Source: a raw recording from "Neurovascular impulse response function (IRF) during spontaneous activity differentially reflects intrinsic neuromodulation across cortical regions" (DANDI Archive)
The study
The authors use widefield imaging of dorsal cortex in awake, head-fixed mice to ask whether the coupling between spontaneous neuronal activity and haemodynamics depends on neuromodulation.

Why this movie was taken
It is one of many resting-state recordings, not chosen for its content, and may be uneventful. Female Thy1-jRGECO1a mouse Thy1_301, implanted cannula, window over one hemisphere, anterior up (picture may be rotated or mirrored). No stimulus or drug is stated. Three panels show the same field: left, neuronal calcium (jRGECO1a, -4.0 to +5.2% dF/F); middle, norepinephrine (GRAB-NE, ±3.0% dF/F); right, total haemoglobin, i.e. blood volume (±2.0 uM). Brighter is above, darker below, each pixel's clip median, so steady differences are removed. Single cells are not resolved; outside the exposed cortex is black. The clip is a 54 s excerpt, 181 frames, 0.3 s apart; in the middle and right panels every other frame is interpolated. Fluorescence was corrected for haemoglobin absorption, but vessel artefacts can remain; motion and bleaching were not corrected. Maps are smoothed; no spatial scale. Pupil, whisking and body movement were logged, not shown; pupil ranges 8 to 17% of eye diameter (recording median 15).

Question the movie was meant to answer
How do spontaneous calcium, norepinephrine and blood volume signals vary across cortex and time, and how do they relate to one another?

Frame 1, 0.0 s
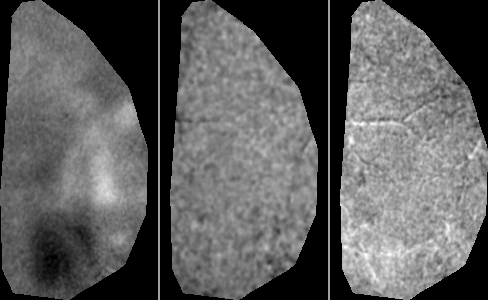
The dorsal cortex of this awake mouse is a sheet of interconnected areas that stays active without any stimulus. Thy1-driven jRGECO1a, mostly in excitatory pyramidal neurons, reports their pooled spiking and dendritic calcium. GRAB-NE reports extracellular norepinephrine, which locus coeruleus axons release widely as arousal changes. Haemoglobin reports blood volume, set by arterioles and pial vessels. In other work, active neurons and astrocytes dilate arterioles over about a second, while norepinephrine can constrict them, so arousal could alter how closely blood follows activity. The recording probes that relationship.

At this moment the neurons are regionally divided rather than globally active. Calcium is well below its median in a posterior territory, probably visual cortex, and raised in an elongated lateral patch just anterior to it, probably somatosensory, perhaps barrel cortex (assuming the straight edge is the midline). Norepinephrine is near its median and nearly uniform, giving no sign of a surge. Blood volume is near or slightly above median, a little higher posteriorly, and does not mirror the calcium pattern; it may still reflect earlier activity, which one frame cannot show. Paired bright and dark edges along a transverse surface vessel could be calibre change or slight brain movement.

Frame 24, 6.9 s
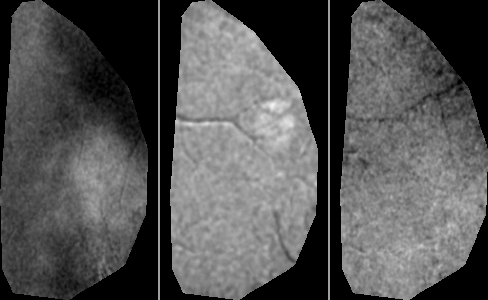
Cortical neurons are active in brief regional bursts, and blood volume begins to follow them locally. The posterior, probably visual, area fell silent repeatedly until 2.7 s, was strongly active at 4.2–4.5 and 5.4–6.3 s with a brief drop between, and is low again. A lateral, probably somatosensory, population fired at 0.3–0.9 s, flared at 4.5 s and was below median about a second later, so these areas do not simply share one rhythm. Calcium is now low across most of the cortex except a moderate lateral patch.

GRAB-NE rose by about 1.2% at 0.6 s, dipped at 2.4 s, then mostly stayed modestly above median. A mutant sensor blind to norepinephrine shows swings this large and fast in another mouse, and the logged pupil narrowed from 17 to 13%, so this is weak evidence for locus coeruleus release. The anterolateral patch was brightest at 0.6 s and returned at 3.0 and 6.6 s while local blood was low, so residual haemoglobin correction probably explains it.

Blood volume also swung across the window within about a second, so motion or systemic pulsation probably contributes. Relative to that shared swing, lateral blood rose by about 0.8 µM at 1.8 s, a second after the lateral burst, and the posterolateral excess now follows the visual burst. Both suit arteriolar dilation.

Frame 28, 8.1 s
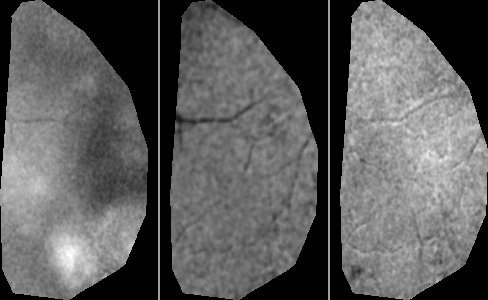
Different cortical areas are now firing in rapid alternation while GRAB-NE falls and blood volume rises. Posterior, probably visual, neurons were moderately active at 7.5 s, silent enough to reach a deep trough at 7.8 s, and strongly active in a compact focus at 8.1 s. A lateral, probably somatosensory, population peaked during that trough and is now below median. Synchronous volleys separated by inhibition could produce such reversals. Awake mouse visual cortex has spontaneous bouts near 5 Hz (PMC12894671), but 0.3 s sampling cannot establish that rhythm or the direction of spread.

GRAB-NE dropped from above to below median nearly everywhere by 7.8–8.1 s. A real fall in release is possible, but the drop is as fast as those of a sensor that cannot bind norepinephrine, and blood volume was rising, so haemoglobin or motion could explain it. Blood volume rose mainly by 8.1 s, including anterior cortex, without yet matching the posterior focus, which is too recent for dilation. Delayed responses to earlier bursts may contribute, but so could systemic pulsation. The anterolateral norepinephrine patch faded as local blood volume recovered, keeping haemoglobin contamination plausible.

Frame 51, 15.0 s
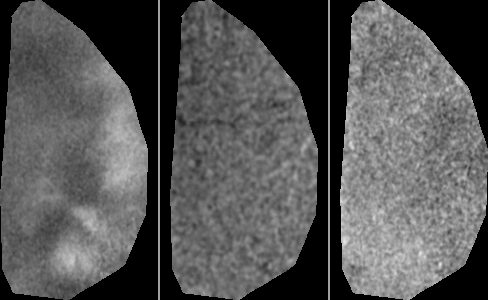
Cortical areas are still active in separate bursts, now interrupted by a widespread pause. Lateral, probably somatosensory, neurons burst at 10.2 s. Posterior, probably visual, neurons quieted by 10.5 s, when a narrow oblique strip medial to the silent lateral territory was active. By 11.1–11.4 s calcium was deeply low over most of the cortex, before lateral and then anterolateral neurons fired strongly. Shared withdrawal of excitation could produce such a pause, with local or thalamic drive sparing the lateral areas. The posterior area was active again by 12.3 s, and now both territories are moderately active, so they do not strictly alternate.

GRAB-NE was mostly below median from 10.8 to 12.0 s, near it at 12.6 s and slightly low again now, with no sustained change that would indicate release.

Blood volume surged at 8.4 s, most where anterolateral neurons had just fired and least over the visual area that had just fallen silent. It fell by 10.8 s and peaked at 12.6 s, anteriorly and centrally, about a second after anterior and anterolateral firing at 11.7 s. Posterior blood has been relatively high since 13.2 s, following the visual bursts. Delayed local dilation fits these patterns, while the shared rise and fall still suggests a systemic or motion component.

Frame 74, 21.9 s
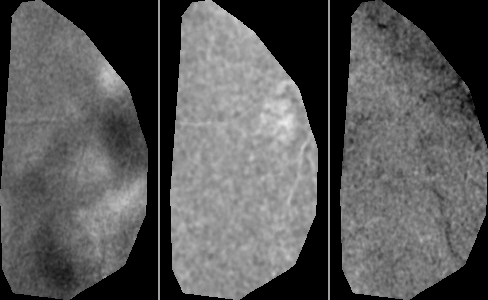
Cortical neurons passed through a broad pause at 17.1–18.0 s, with most of the cortex well below median, and returned to regional bursts. Just before it, at 16.2 s, an anterolateral group fired strongly in otherwise patchy, low cortex, followed by a lateral burst at 16.5 s. The posterior, probably visual, area kept a small focus at 17.4 s, fell silent at 17.7 s, was strongly active at 18.3–18.9 s and was in a deep trough by 19.5 s, when lateral areas were active. Lateral neurons were silent at 19.8–20.1 s, burst at 21.0 s and joined near-global activity at 21.3 s. Such fast reversals suggest synchronized volleys followed by inhibition.

GRAB-NE was low at 17.4–18.0 s, fluctuated, and is now raised. The logged pupil stayed small, so arousal is not independently supported. Opposite changes along vessels, and the returning anterolateral patch beside low blood volume, favour haemoglobin contamination.

Blood volume dipped at 16.2 s and peaked at 17.4 s. An anterolateral excess at 16.8–17.4 s lay where neurons had fired at 16.2 s, a delay that suits local dilation, although the window-wide part needs another cause. Paired vessel edges in all three signals at 19.5 s favour brain movement over calibre change.

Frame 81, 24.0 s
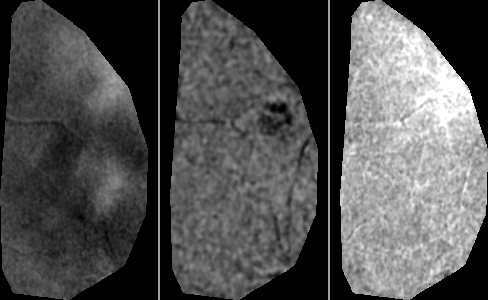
Cortical activity passed from regional bursts into a broad pause, while blood volume rebounded, most strongly anterolaterally. Calcium rose in an anterolateral population at 22.8 s and was strong there at 23.4 s, alongside an oblique, more medial strip. By 23.7 s most of the cortex was low, probably through shared loss of excitation, and a lateral, probably barrel-cortex, group has since recovered.

Blood volume was lowest near 22.8 s. A branching surface vessel brightened anterolaterally by 23.4 s, before the surrounding tissue filled in at 24.0 s, when it stood about 0.9 µM above the window average. This follows the local burst by about a second, as arteriolar dilation would, although the whole-window rise also suggests a systemic or motion component.

GRAB-NE fell from its 22.2 s high to well below median. Reduced release could contribute, but its anterolateral patch inverted as blood volume surged there, as it did around the blood peak at 17.4 s, strongly favouring haemoglobin contamination.

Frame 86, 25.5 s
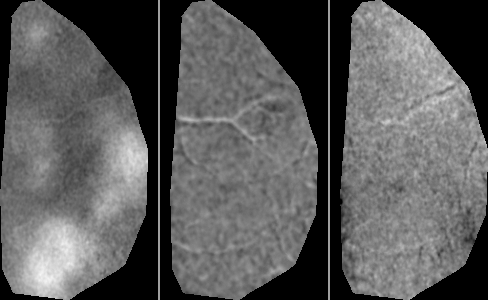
Cortical neurons recovered from the shared pause and settled into strong posterior and lateral bursts. Calcium first rose in two strips flanking the probable visual area at 24.3 s, then moderately across medial and anterior cortex at 24.6 s. Posterior neurons fired in a compact focus at 24.9 s, fell silent at 25.2 s and returned over a larger area at 25.5 s, now together with an elongated lateral, probably somatosensory, band. Such reversals fit rhythmic volleys separated by inhibition; a 5 Hz rhythm sampled every 0.3 s would look like this alternation, but so would a slower one.

Window-wide blood volume fell within 0.6 s, but the anterolateral excess outlasted it, staying 0.6–0.8 µM above the window average through 25.2 s. That persistence fits dilation after anterolateral neurons stayed relatively active through the pause, while the relative posterior deficit follows posterior silence. No clear posterior blood rise has yet followed the new bursts, which are too recent.

GRAB-NE rose toward median by 24.6 s, then flattened slightly below it. Its anterolateral trough faded and its vessels inverted as blood fell, again favouring haemoglobin or motion artefact over local release.

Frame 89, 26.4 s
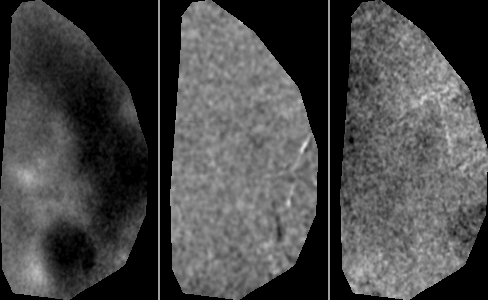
Cortical neurons went from regional bursts to brief, nearly cortex-wide activity, then a selective collapse. Lateral, probably barrel-cortex, neurons fired at 25.8 s in one of the strongest bursts so far, just as the posterior, probably visual, area fell silent. By 26.1 s most areas were moderately active, with small medial and lateral foci. At 26.4 s a deep trough fills lateral and anterior cortex, including the territory that had just burst. A separate round trough marks the probable visual area, while medial cortex stays near median. Recurrent excitation recruiting strong inhibition, or sudden loss of thalamic drive, could silence these areas; medial networks probably kept separate input.

GRAB-NE stayed close to median throughout, rising slightly at most, so these calcium swings need no matching norepinephrine surge.

Blood volume fell anteromedially by 25.8 s. Anterolateral vessels are now slightly brighter, possibly early dilation after the lateral burst, but the change is weak, and shifting vessel contrast in the norepinephrine signal suggests motion or haemoglobin artefact.

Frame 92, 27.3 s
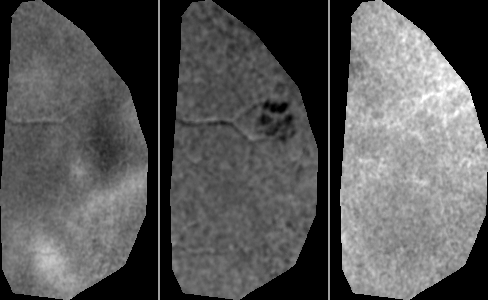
Cortical neurons escaped the deep lateral and posterior silence within 0.3 s and, after a quiet interlude, resumed regional bursting. At 26.7 s medial and anterior cortex was moderately active, and only a shallow lateral trough remained. By 27.0 s calcium was almost evenly a little below median. Now an elongated focus in the probable visual area and an oblique lateral band, probably somatosensory, fire together, while a lateral patch just anterior to them is low again. Such quick recovery suits brief synchronized inhibition or lost thalamic drive better than lasting suppression.

Blood volume rose across the whole window by 27.0 s, most along the anterolateral vessels, and remains high. It trails the near-cortex-wide activity of 26.1 s by about a second, so arteriolar dilation could contribute, but its 0.6 s true sampling could also alias breathing or heartbeat.

GRAB-NE fell widely as blood rose, darkest along a transverse vessel and the anterolateral patch, strengthening the contamination reading; an actual fall in norepinephrine remains possible.

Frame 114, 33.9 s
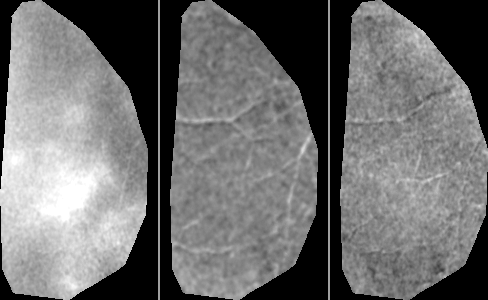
Neurons across medial and central cortex have joined in the broadest, strongest activation so far, after several seconds of shifting regional bursts and silences. Posterior, probably visual, and lateral, probably barrel, groups fired at 28.5 s, and most of the cortex paused at 30.3 s. A compact medial, perhaps retrosplenial, focus and a central patch were active at 30.6 s. The visual area burst strongly at 31.5 s and was deeply silent by 32.1–32.4 s beside an active central territory. At 33.9 s calcium peaks centrally, probably in parietal or trunk somatosensory cortex, and is weakest laterally. Recurrent recruitment or movement-related input could drive this: logged body movement at 32–34 s was the highest so far.

GRAB-NE is only near or slightly above median, so no clear surge accompanies the activation, though a later rise is possible. Its swings over about a second more often oppose blood volume, but both were low at 31.8 s, so haemoglobin contamination cannot explain everything.

Blood volume rebounded by 32.4–33.0 s and is now moderate. Its central excess, about 0.4 µM at 33.6 s, follows central firing at 32.1–33.0 s by about a second, as local dilation would; a response to the present peak would come later.

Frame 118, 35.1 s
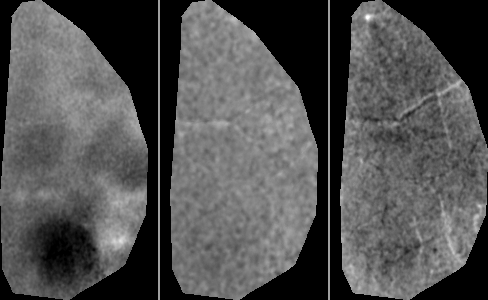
Cortical neurons ended their broad activation abruptly, and the probable visual area then fell silent as a unit. By 34.2 s calcium in the central peak had dropped to moderately above median, leaving small posterior, lateral and medial foci. Two lateral populations were active at 34.5 s, and an oblique, probably barrel-cortex, band fired at 34.8 s before falling below median. The round posterior trough appeared at 34.8 s and deepened by 35.1 s, beside a posterolateral focus, perhaps lateral visual or auditory cortex, that stayed active. Such a sharp boundary suggests area-specific loss of thalamic drive or local inhibition rather than global suppression; slow jRGECO1a decay may explain some of the deepening.

Blood volume fell across the window, most strongly anteriorly. Central and medial cortex kept about 0.2 µM more than the window average through 34.8 s, where the activation had been strongest. Local dilation could hold up that weak excess, but part of it began before the calcium peak, so earlier central firing also contributes. GRAB-NE was slightly raised at 34.8 s and is now near median, so no surge has followed; its opposing vessel contrast again suggests artefact.

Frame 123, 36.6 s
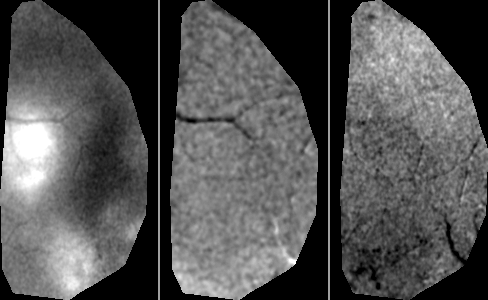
Cortical activity moved from rapid lateral reversals to a strong medial burst. Calcium was low across most of the cortex at 35.4 s, as the probable visual area rose from its trough and lateral, probably barrel, neurons fell silent. The lateral population recovered, fired in an oblique band at 36.0 s and was low again by 36.3 s. Within the next 0.3 s, two adjoining medial groups, probably hindlimb or trunk somatosensory and parietal or retrosplenial cortex, fired together, with a weaker posterior visual focus. Shared thalamic or recurrent drive could synchronize them. Body movement is another possible trigger: vessel contrast changes in all three signals hint at brain motion.

Blood volume rose anteriorly but fell posteriorly, about 0.7 µM below the window average over the visual area. That deficit follows the visual silence of 35.1 s by about a second, and the anterior excess follows frontal neurons that stayed relatively active at 35.7–36.0 s, so blood tracks both lost and preserved local activity. Central blood is low because central neurons have been quiet since 35.4 s; the new medial burst offers a further test.

GRAB-NE changed little, with no surge. Its anterolateral patch returned at 35.7–36.0 s without a clear local blood drop, so haemoglobin contamination explains this episode less well.

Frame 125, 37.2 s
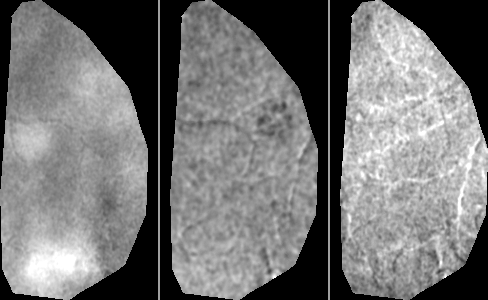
Activity has passed from the medial groups to the probable visual area, where the weak posterior focus grew within 0.3 s into one of the strongest bursts so far. That focus was already separate at 36.6 s, so relay or shared thalamic drive, with the visual population recruited later, fits better than one wave sweeping backward. By 37.2 s the burst had weakened and its peak lay more medially, perhaps through spread within visual cortex or uneven decay. Lateral, probably barrel, neurons largely recovered from their trough, leaving a small residual patch.

Blood volume rose across most of the window, most clearly in branching surface vessels, and least posteriorly. Medial cortex exceeds the window average by about 0.3 µM only 0.6 s after its burst, as early arteriolar dilation would, but the much larger shared rise needs a systemic or motion component. A response to the visual burst would come later.

GRAB-NE rose slightly to 0.4%, with no surge. Its anterolateral patch is nevertheless dark as blood rises, again favouring haemoglobin contamination.

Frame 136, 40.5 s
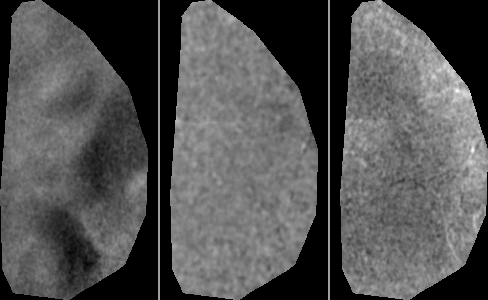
Cortical activity shifted from the probable visual area to lateral, probably barrel, cortex, with a further medial burst between, then visual and lateral territories fell silent. The visual burst split into two foci by 37.8 s, its peak now more lateral, as oblique lateral bands fired. At 38.4 s visual neurons were quiet while a strong lateral focus and a small anteromedial, perhaps frontal motor, group were active; at 38.7 s the medial group fired strongly with a visual focus. Lateral firing persisted through 39.6 s, extending anteriorly. A deep round visual trough at 39.9 s became an oblique trough by 40.5 s, when a large lateral trough replaced the earlier activity. Local inhibition or lost thalamic drive could silence these areas separately, since medial cortex stays near median.

Blood volume peaked about 0.6 µM above the window average in both medial and visual cortex at 37.8 s, roughly a second after each had burst, and visual blood stayed high at 38.4 s. The anterolateral margin is now raised about a second after lateral firing. These two displaced sequences support local arteriolar dilation, superimposed on window-wide swings that may be systemic or motion-related.

GRAB-NE is nearly uniform near median, showing no surge. Its transverse vessel brightened, then inverted by 39.0 s, suggesting artefact.

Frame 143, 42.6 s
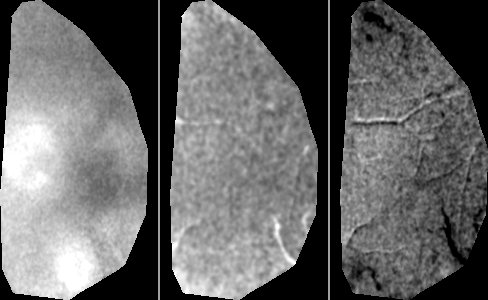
Medial and posterior cortex has moved out of widespread silence into one of the strongest joint activations so far. Calcium was low almost everywhere at 40.8 s and again at 41.7 s. The lateral and anterolateral populations stayed silent until 42.0 s, while the probable visual area burst at 41.4 s, quieted, then fired again from 42.3 s. By 42.6 s a large medial territory, probably hindlimb or trunk somatosensory and retrosplenial or parietal cortex, fires with it, and only lateral, probably barrel, neurons stay relatively low. As at 36.6 s, vessel contrast sharpens with the medial burst; the paired edges on the transverse vessel indicate brain displacement, and logged movement is high, so body movement probably accompanies or drives it.

Blood volume fell by 41.4 s, surged almost everywhere at 42.0 s and dropped by 42.6 s. The lateral and anterolateral excess peaked at 40.8 s and faded over the next second, after those neurons fell silent at 40.5 s, as local dilation would. Medial cortex has meanwhile gained about 0.7 µM over the window average, following medial neurons that led the recovery from 41.4 s.

GRAB-NE is now moderately raised, which could mark beginning arousal, but its bright vessels, dark in the blood signal, make artefact equally plausible.

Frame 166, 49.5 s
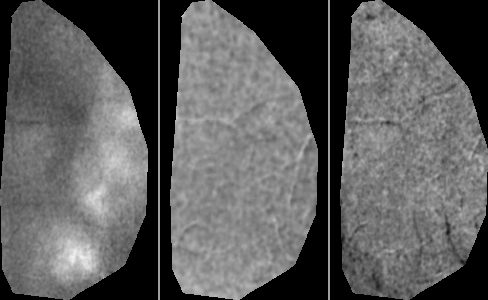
The cortex entered its longest activated episode, with the largest GRAB-NE rise so far. After the joint medial and visual burst, visual neurons fell silent at 43.5 s as frontal, probably motor, and anterolateral neurons took over by 43.8 s. Mean calcium then stayed raised until 47.7 s, with only a pause to near median at 46.2 s; anterolateral neurons burst strongly at 47.1 s beside a central trough. Whisking was the strongest logged and the pupil widened from 10 to 15%, so a movement-linked arousal episode is likely.

GRAB-NE peaked near 1.6% at 43.8 s, was still 1.0% at 45.0 s, dipped at 46.2 s, rose again at 46.8 s and fell to median by 48.0 s. Locus coeruleus release would fit. Yet bright vessels at the peak show haemoglobin or motion artefact, and a mutant sensor in another mouse also rose by about 1.2% as its pupil widened.

Window-wide blood volume averaged about 0.45 µM below median from 43.8 to 48.0 s despite raised neuronal activity, consistent with noradrenergic constriction. Within that fall, medial cortex kept about 0.7 µM more blood than the window average through 43.8 s and 0.4 at 45.0 s, so local dilation after its burst survived.

Visual and oblique lateral, probably barrel, neurons now fire together while anteromedial cortex is quiet and GRAB-NE near median: regional bursting needs no surge.

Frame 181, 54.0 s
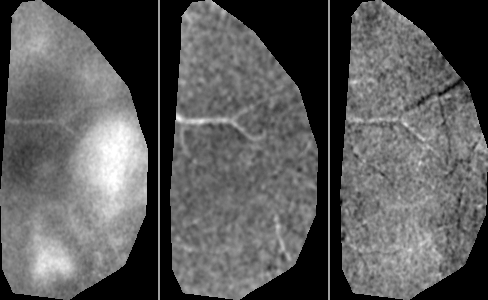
Neurons in the probable visual and lateral, probably barrel, areas again went through burst, silence and renewed burst, while blood volume reached its highest peak so far. The visual area fell silent at 50.4 s as lateral firing shifted centrally, and calcium was widely low at 51.3 s, with the visual trough deepest. Anterolateral neurons fired from 51.9 s and strongly at 52.5 s, visual neurons from 53.1 s, and a large lateral population now fires strongly beside quiet medial cortex. Local excitation followed by inhibition or lost thalamic drive could produce this sequence.

Blood volume, lowest anteromedially at 51.0 s, rose by 52.2 s, dipped, and reached a near window-wide peak at 53.4 s. The shared rise and collapse within 0.6 s favour systemic change or motion. On top of it, lateral and anterolateral blood stood 0.3–0.6 µM above the window average at 52.8–53.4 s, after the bursts there, and visual cortex changed from a deficit to an excess by 54.0 s, about a second after its own. Local dilation fits both.

GRAB-NE rose modestly at 50.4 s, then fell below median. Its anterolateral dark patch deepened with high local blood and vanished as blood fell, favouring haemoglobin contamination over local norepinephrine loss. Across this clip, regional bursting recurred without GRAB-NE surges, and relative blood volume followed local activity by about a second.

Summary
Thy1-expressing neurons, mostly excitatory, kept this awake cortex active through regional bursts, silences and occasional broad recruitment. The probable visual area behaved as a compact unit: it was in a trough at 0.0 and 21.0 s, burst near 37 s, and was active again at 54.0 s beside a strong lateral, probably barrel-cortex, burst. Reversals within 0.3–0.6 s suggest synchronized excitation followed by inhibition or lost thalamic drive. Most of the cortex paused together at 11.4, 18.0, 23.7, 40.8 and 51.3 s, whereas medial and central neurons joined broad activations at 33.9 and 42.6 s.

GRAB-NE changed more uniformly. Its largest rise peaked at 43.8 s within an activated episode lasting to about 47.7 s, with raised calcium, strong whisking, a widening pupil and low blood volume. This fits locus coeruleus release during arousal, with artefact inflating it. Blood volume often swung across the whole window within about a second, peaking at 27.0, 42.0 and 53.4 s; systemic pulsation and brain movement probably dominate these shared swings. Beneath them, blood shifted toward whichever areas had fired about a second earlier.

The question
The movie answers much of it. Calcium is regional and fast; the window average carries about 46% of its variance, against 67% for blood volume and 80% for GRAB-NE.

Locally, blood follows neurons. With the window average removed, blood correlates with calcium at 0.6–1.8 s, most strongly near 1 s (r about 0.45, under 0.1 after time shifts). Every area tested shows it; visual and medial blood at 37.8 s, medial blood at 42.6–45.0 s and the visual deficit after silence at 36.0 s are clear cases. It is weaker but present in another recording of this mouse. This fits arteriolar dilation. The shared component behaves differently: window-wide calcium does not predict a later blood rise. In earlier work, visual-cortex blood signals also split into a local neural part and a global part that correlated with pupil diameter (PMC4922613).

GRAB-NE and blood move oppositely over several seconds (r about −0.85, −0.69 without the main episode), as noradrenergic constriction would predict. Contamination is not excluded: the anterolateral patch mirrors local blood, a mutant sensor shows equally large fast swings and a rise with pupil dilation, and non-sensor fluorescence can explain much of a GRAB-NE response (PMC12119086). With one main episode, this clip cannot show whether neuromodulation changes the coupling.

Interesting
1. The probable visual area alternated between strong activity and sharply bounded silence in successive samples from 24.9 to 26.4 s. This could be a brief bout like the spontaneous 5 Hz oscillations of awake visual cortex (PMC12894671). I am confident of the reversals, not of the rhythm, which does not persist through the clip. Imaging at 30 Hz or faster with thalamic recordings would test it.

2. Medial and visual groups were recruited in close sequence at 36.6–37.2 s and together at 42.6 s, with vessel displacement, high logged movement and a GRAB-NE rise around the second. Body movement could drive both cortex and locus coeruleus. Confidence is moderate; movement, whisking and pupil traces could be aligned to many such bursts.

3. Lateral and visual neurons burst together while medial cortex stayed quiet at 54.0 s, yet sometimes alternated (25.8 s). Shared thalamic or corticocortical input may set this. The changing pattern is clear, its cause is not. Selective silencing of either area would help.

4. In a clip of this mouse under noradrenergic receptor blockade, relative blood lagged calcium by about 4 s instead of one. Blockade might slow coupling, but calcium was also slower and the animal stiller. Confidence is low; matched behavioural states would test it.

